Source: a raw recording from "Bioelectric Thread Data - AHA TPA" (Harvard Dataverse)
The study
The authors seed fibrin threads with human iPSC-derived cardiomyocytes (WTC-GCaMP6f line) and 5% cardiac fibroblasts, meant to carry excitation between pieces of heart tissue. The collection covers threads in culture, threads bridging engineered tissues and sutures in a rat heart.

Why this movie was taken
It is one of repeated, non-independent trials on one thread, unpaced or paced at 0.5-2 Hz, to measure its electrical and calcium behaviour. RPMI/B27 culture is inferred from file names. Four panels show one field. Top: voltage-dye camera (di-4-ANEPPS), raw left, -dF/F (0-2%) right; dominated by motion and vibration, not a reliable voltage readout. Bottom: GCaMP6f, raw left, dF/F (0-15%) right, brighter = higher calcium. Channel identities are inferred. Pacing site logged as "top right"; 12 pulses, first at 0.29 s, then every 0.667 s; a pulse does not imply a response. 409 frames of 20 ms (averaged from 1 ms), 0-8.18 s, 60 µm per pixel before 2x enlargement. Change is against a running baseline (2 s top, 4 s bottom), smoothed, damped in dim areas. Motion is uncorrected; use of a contraction blocker is unrecorded; glow beside tissue can be scattered light.

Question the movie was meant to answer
Does calcium in the thread change during 1.5 Hz pacing, where and when, and how does this relate to the pulses?

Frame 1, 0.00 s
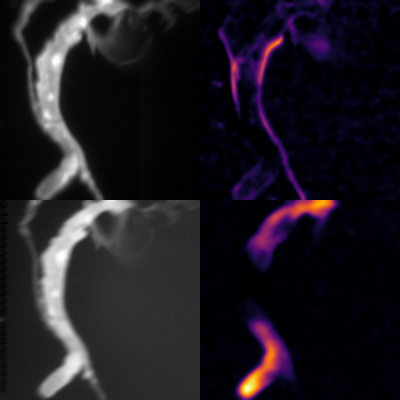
The system is a fibrin thread about a millimetre wide, seeded with iPSC-derived cardiomyocytes and a few cardiac fibroblasts and meant to work as a living conduction cable. In cardiac muscle generally, a depolarized myocyte passes current to its neighbours through gap junctions. Its action potential opens L-type calcium channels, and the entering calcium, amplified by store release, drives contraction. GCaMP6f reports that calcium rise, which lags the voltage and outlasts it. Pacing at 1.5 Hz tests whether each pulse recruits the cells, and whether excitation travels the whole thread.

The thread is already active 0.29 s before the first logged pulse. Calcium is raised in the upper arm, most strongly at its far end near the logged pacing site, and in the lower arm, most strongly at its blunt tip, while the middle stays at baseline. The middle is bright in raw GCaMP6f, so its silence is not simply missing material, though some of that glow could be autofluorescence. The two zones may be separate spontaneous foci about to converge, or the remains of an earlier beat; one frame cannot give direction. The slender side strands show little or no calcium change. The voltage-dye signal follows the thread's edges, as movement would produce, so I draw no voltage conclusion.

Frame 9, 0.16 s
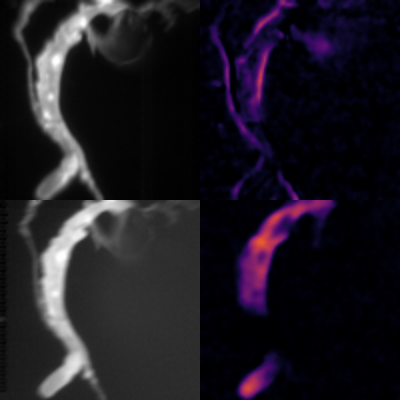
The thread is conducting a calcium wave away from the end near the logged pacing site. The leading edge of raised GCaMP6f dF/F advances down the upper arm into the previously quiet middle, covering roughly 3 mm in 0.16 s, or about 2 cm/s. That is slow beside native ventricle (tens of cm/s), and suggests weak coupling or excitability among immature myocytes. The far end of the upper arm, probably activated first, is already dimming as calcium is pumped back into stores and out of the cells.

The lower arm is recovering: calcium falls first nearest the middle and last at the blunt tip, and this trailing edge recedes at about the speed of the upper front. This is best read as the tail of a preceding wave travelling the same way, so my earlier idea of two converging foci now looks unlikely. Regional differences in calcium decay could contribute. Since no logged pulse has yet occurred, this wave is either spontaneous or left from stimulation before the record.

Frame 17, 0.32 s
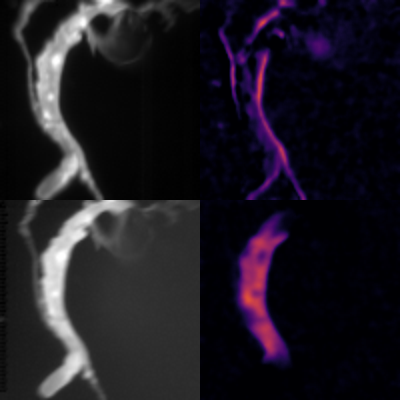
The same calcium wave keeps travelling down the thread, through the previously quiet middle to the bend where the lower arm begins. Its front covers about 3.5 mm in 0.16 s, just over 2 cm/s, so conduction neither fails nor clearly slows. Behind it, calcium at the upper end falls to the display's baseline in sequence from the far end, as expected if each region clears calcium after a similar delay.

The lower arm finishes dimming, blunt tip last, at about 0.26-0.30 s, supporting the earlier-wave reading. About 10 mm of thread is raised at once and the gap ahead of the front was about 3 mm, so at 2 cm/s each region stays raised for roughly 0.5 s and low for about 0.15 s. That cycle of about 0.65 s is close to the 0.667 s pacing interval, so the thread was possibly already being driven, though a similar spontaneous rhythm would fit.

The first logged pulse, at 0.29 s, cannot have launched this wave. No new calcium rise appears near the logged site 30 ms later, too soon to call failure. The voltage-dye signal still follows edges, now along the lower thread, consistent with movement.

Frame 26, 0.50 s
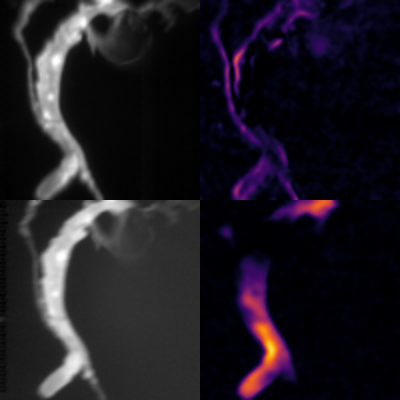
The thread starts a second calcium wave while the first is finishing. The first wave rounds the bend and fills the lower arm, reaching the blunt tip at about 0.42 s, some 2 mm in 0.1 s, so the bend does not block conduction. Calcium is highest at the bend, where reporter level, motion or local release could differ. Behind the wave, the upper arm clears.

New GCaMP6f signal appears at the end near the logged pacing site by 0.36 s and is clear about 85 ms after the first pulse, then spreads down the arm at roughly 2 cm/s. This fits capture. Part of the delay is calcium's lag behind voltage, and part may be conduction from beyond the view, because the thread leaves the field at this end. A spontaneous beat could coincide; a repeated fixed delay would decide. Those cells had therefore regained excitability while the lower thread was still active.

A small group of cells on the slender side strand also brightens from about 0.36 s and stays put, probably a local calcium transient separate from the travelling wave.

The voltage-dye signal briefly fills the lower arm just before calcium arrives there, possibly depolarization, but movement remains a sufficient explanation.

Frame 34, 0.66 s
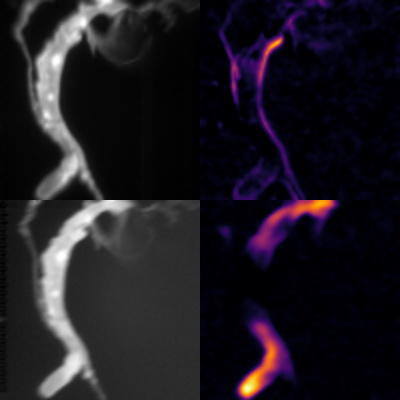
The thread carries two calcium waves at once: the second advances down the upper arm while the first ends in the lower arm. The new front covers about 3 mm in 0.16 s, near 2 cm/s, and the first wave's trailing edge recedes at a similar rate. A stretch of low calcium therefore stays between them, so the second wave probably keeps meeting excitable cells.

Calcium now falls at the bend but keeps climbing at the blunt tip, which becomes the highest region about 0.25 s after the wave arrived. The bend's earlier lead was thus at least partly timing, and the slow rise suggests gradual release in immature myocytes or reporter lag.

The GCaMP6f pattern in the main thread nearly matches that at 0.00 s, so the cycle is close to 0.667 s. That matches the pacing interval and strengthens the case for earlier driving, though not proof. The side-strand spot, absent at 0.00 s, is still bright, so it is not in step with the thread's beat.

The voltage-dye signal switches from the thread's outer to inner edge, as sideways movement would produce.

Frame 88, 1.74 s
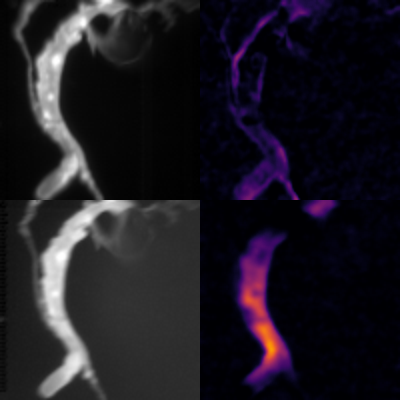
The thread is sustaining one calcium wave per pulse, and each follows the same route. GCaMP6f signal reappears near the logged pacing site at about 1.04 s and again at 1.71 s, both 85-90 ms after the second and third pulses (0.96 and 1.62 s) and matching the first. This repeated timing strengthens the case for 1:1 capture, although a spontaneous rhythm of the same period would look alike; unpaced or differently paced trials would separate them.

The second pulse's wave is now passing the bend into the lower arm as the third begins. Each wave therefore takes slightly longer than one pacing interval to cross the visible thread, about 0.71 s, so the calcium at the blunt tip belongs to the previous beat. Matching phases show no clear beat-to-beat alternation or dropped wave, so the cells regain excitability within 0.667 s. Whether their calcium release has fully recovered cannot be told from equal beats.

The voltage-dye edge signals also recur at this rhythm, probably because calcium-triggered contraction moves the thread each beat.

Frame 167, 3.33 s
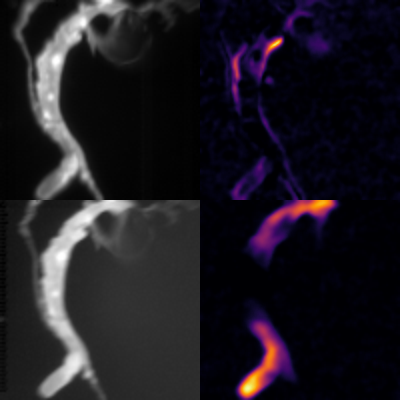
The thread is still answering each pulse with a single travelling calcium wave, and its state has not visibly changed. GCaMP6f signal is absent near the logged pacing site 50 ms after the fifth pulse (2.96 s) but present by 130 ms, consistent with the earlier delays. The preceding wave crosses the middle at about 2 cm/s as before, and the pattern at 3.33 s nearly matches that at 2.67 s, with no visible slowing, block or alternation. This supports 1:1 capture, though a spontaneous rhythm of equal period remains possible.

Cells near the pacing site show baseline dF/F for only about 0.1-0.15 s per beat, and even then they are hardly at rest: raw GCaMP6f goes on falling until just before the next rise, with almost no flat resting phase. The displayed baseline is thus the trough between beats, and calcium probably does not fully clear at 1.5 Hz.

Two small spots in the upper arm stay low in dF/F on each passage and coincide with bright raw GCaMP6f spots. They are probably clumps with high resting fluorescence or unresponsive cells. Excitation passes around or through them, so they do not block conduction.

A separate tissue fragment beyond the thread's upper end brightens once, at about 2.5-3.0 s, probably an independent local beat.

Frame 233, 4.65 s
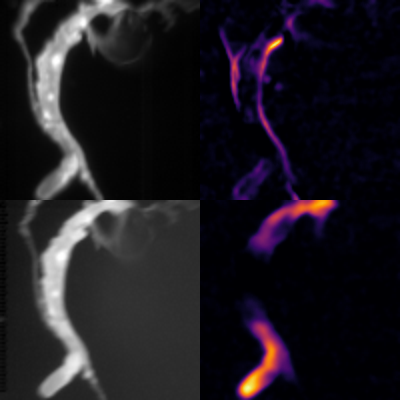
The thread is still producing one calcium wave per pulse, with no visible change in its state after seven logged pulses. GCaMP6f signal is absent near the logged pacing site 40 ms after the seventh pulse (4.29 s) and weakly present by 120 ms, matching earlier beats. The preceding wave again crosses the middle and bend at about 2 cm/s, and the patterns at 3.33, 3.99 and 4.65 s nearly coincide. The cells thus show no obvious fatigue, alternation or block. A free-running rhythm would have to keep the same phase as the pulses throughout, which is increasingly unlikely.

Response size varies consistently by region: dF/F peaks lower in the middle than at the bend and blunt tip. Raw GCaMP6f is brighter in the middle, so background fluorescence probably dilutes the signal, but the absolute rise there is also roughly a quarter smaller. Dilution alone is therefore not enough; weaker calcium release or fewer responding myocytes in the middle is probable too.

The voltage-dye edge signals differ more between 3.33 and 4.65 s than calcium does. My earlier contraction explanation is therefore incomplete; vibration or bath movement probably adds to them.

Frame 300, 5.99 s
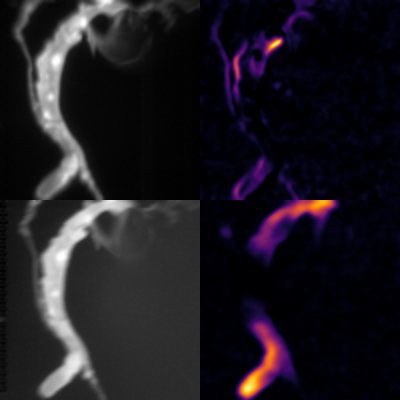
The thread is still carrying one calcium wave per pulse after nine logged pulses, and its conduction has not visibly changed. GCaMP6f signal is absent near the logged pacing site about 25 ms after the ninth pulse (5.63 s) but present by 125 ms. Meanwhile the preceding wave, presumably from the eighth pulse (4.96 s), reaches the blunt tip at about 5.76 s. Pulse to tip therefore takes about 0.8 s, of which some 0.71 s is travel along the visible thread, still longer than the pacing interval. The front keeps its pace of about 2 cm/s, and the 4.65, 5.33 and 5.99 s patterns nearly coincide. The cells thus sustain excitation at 1.5 Hz with calcium responses of steady size, and the unchanging delay makes a coincidental spontaneous rhythm unlikely.

The small spot on the slender side strand beside the upper arm brightens again, from about 5.7 s, after some five seconds of silence. It rises within about 0.2 s, decays more slowly and stays put, and raw GCaMP6f brightens with it, the form of a calcium transient. The dye edge signals along that strand recur with the thread's beats, whereas the spot does not, so movement is a poor explanation. It is probably a small island of myocytes beating slowly on its own, not recruited by the travelling wave.

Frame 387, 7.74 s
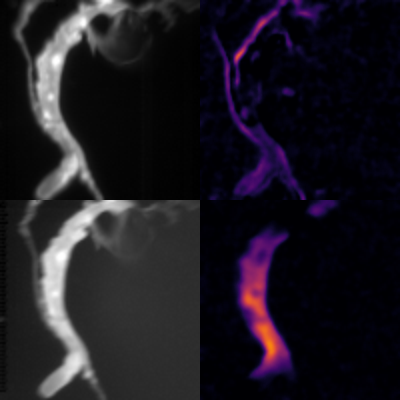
The thread is still carrying one calcium wave per pulse through the twelfth and last logged pulse (7.63 s), with no visible change in conduction. GCaMP6f signal is absent near the logged pacing site about 30 ms after that pulse and weakly present by 115 ms, while the preceding wave has reached the bend. The pattern nearly repeats that at 7.08 s, and 7.32 s matches 5.99 s, so the cells show no obvious slowing, block, alternation or fading of the calcium response.

Calcium near the pacing site is still reaching its trough at about 7.6 s, just as the pulse arrives, so recovery leaves little spare time at this rate.

Other small islands fire on their own schedule. The side-strand spot fades by about 6.3-6.5 s, another site farther along that strand brightens once at about 6.6-7.3 s, and the separate fragment beyond the thread's upper end brightens again at about 7.0-7.5 s. Each stays local while the thread beats every 0.667 s, so these myocytes are probably not electrically coupled to it well enough to be driven.

The next pulse would fall after the recording ends, so this trial cannot show whether waves stop without pacing. Capture is strongly supported by the unchanging delay, though this recording alone cannot strictly exclude a spontaneous rhythm of equal period.

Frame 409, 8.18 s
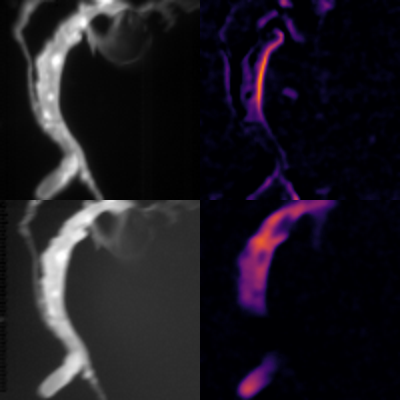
The thread ends the record as it began, launching a new calcium wave before the old one has finished. The twelfth pulse's response strengthens near the logged pacing site, and its GCaMP6f front runs down the upper arm into the middle at about 2 cm/s. The earlier wave peaks at the bend, then about 0.1 s later at the blunt tip, which is still clearing at 8.18 s. The stretch of low calcium between the waves moves down with them, so the new front again meets excitable cells.

This pattern matches the one described at 0.16 s, twelve pacing intervals earlier. The rhythm therefore held its phase to the pulses throughout and was already in that phase before the first logged pulse. The delay from pulse to calcium near the pacing site varied by only a few milliseconds over the twelve beats, which a free-running rhythm would hardly match. Unlogged earlier pacing explains this best.

The voltage-dye signal grows along the upper arm's inner edge as calcium rises there, probably reflecting contraction-driven movement.

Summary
The fibrin thread works as an excitable cable. Cardiomyocytes probably depolarize their neighbours through gap junctions, and GCaMP6f reports the calcium rise that follows. A wave was already under way at 0.00 s, before the first logged pulse at 0.29 s, with an earlier wave finishing in the lower arm. New waves then appeared near the logged pacing site at about 0.38, 1.04 and 1.71 s, and once per pulse to the end. Each ran down the upper arm, through the middle and round the bend to the blunt tip at about 2 cm/s. Crossing the visible thread took about 0.71 s, and pulse to tip about 0.8 s, both longer than one beat, so the thread often carried two waves separated by a stretch of low calcium. Calcium hardly rested between beats: it fell almost until the next rise. Twelve new waves followed the twelve pulses, with no dropped beat, alternation, slowing or loss of response size through 8.18 s.

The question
Calcium clearly changes during 1.5 Hz pacing. It rises once per 0.667 s along the main thread, sweeping from the logged pacing end to the blunt tip. Near the pacing site it begins 85-90 ms after every pulse, varying by only a few milliseconds; some of that delay may be conduction from beyond the view, where the thread leaves the field.

Capture is strongly supported. In two unpaced trials of this dataset the thread beat only once in 8 s, starting near the middle and spreading both ways. In other trials it followed 1.7 Hz beat for beat and 1.9 Hz at every second pulse. The waves before the first logged pulse therefore most likely come from pacing already running, though this recording cannot show that, and it ends before pacing visibly stops. The voltage-dye signal is dominated by motion at the edges. Inside the thread it rises shortly before calcium on each beat, which depolarization would explain, but movement is not excluded.

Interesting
1. The thread conducts slowly enough that its ends belong to different beats. This is clear for calcium; weak coupling or immature sodium-channel excitability is a guess. Strands of mouse stem-cell-derived myocytes also conduct slowly, at about 5.5 cm/s against 35 cm/s in ventricular cells [PMC4585316]. Motion-controlled voltage mapping, connexin-43 staining and gap-junction or sodium-channel drugs could separate these.

2. At 1.5 Hz, the middle and lower thread give about half the calcium response of an unpaced beat, whose transient lasts about 1 s. Incomplete calcium clearance and refilling would explain this, and with refractoriness the 2:1 response at 1.9 Hz; reporter lag could contribute. Responses are also smaller in the middle than at the bend and blunt tip, in absolute as well as relative terms, so background fluorescence is not the whole cause. Ratiometric calcium imaging, caffeine-evoked store release and histology could test these.

3. Small islands beside the thread beat by themselves. The side-strand spot rose at 0.36 and 5.7 s, another site on that strand at about 6.6 s, and a separate fragment at about 2.5 and 7.0 s. Their transients recur seconds apart while the thread beats at 1.5 Hz, so they are probably spontaneous and uncoupled; movement does not fit their timing. Staining for myocytes and connexin-43 along the strand could decide.

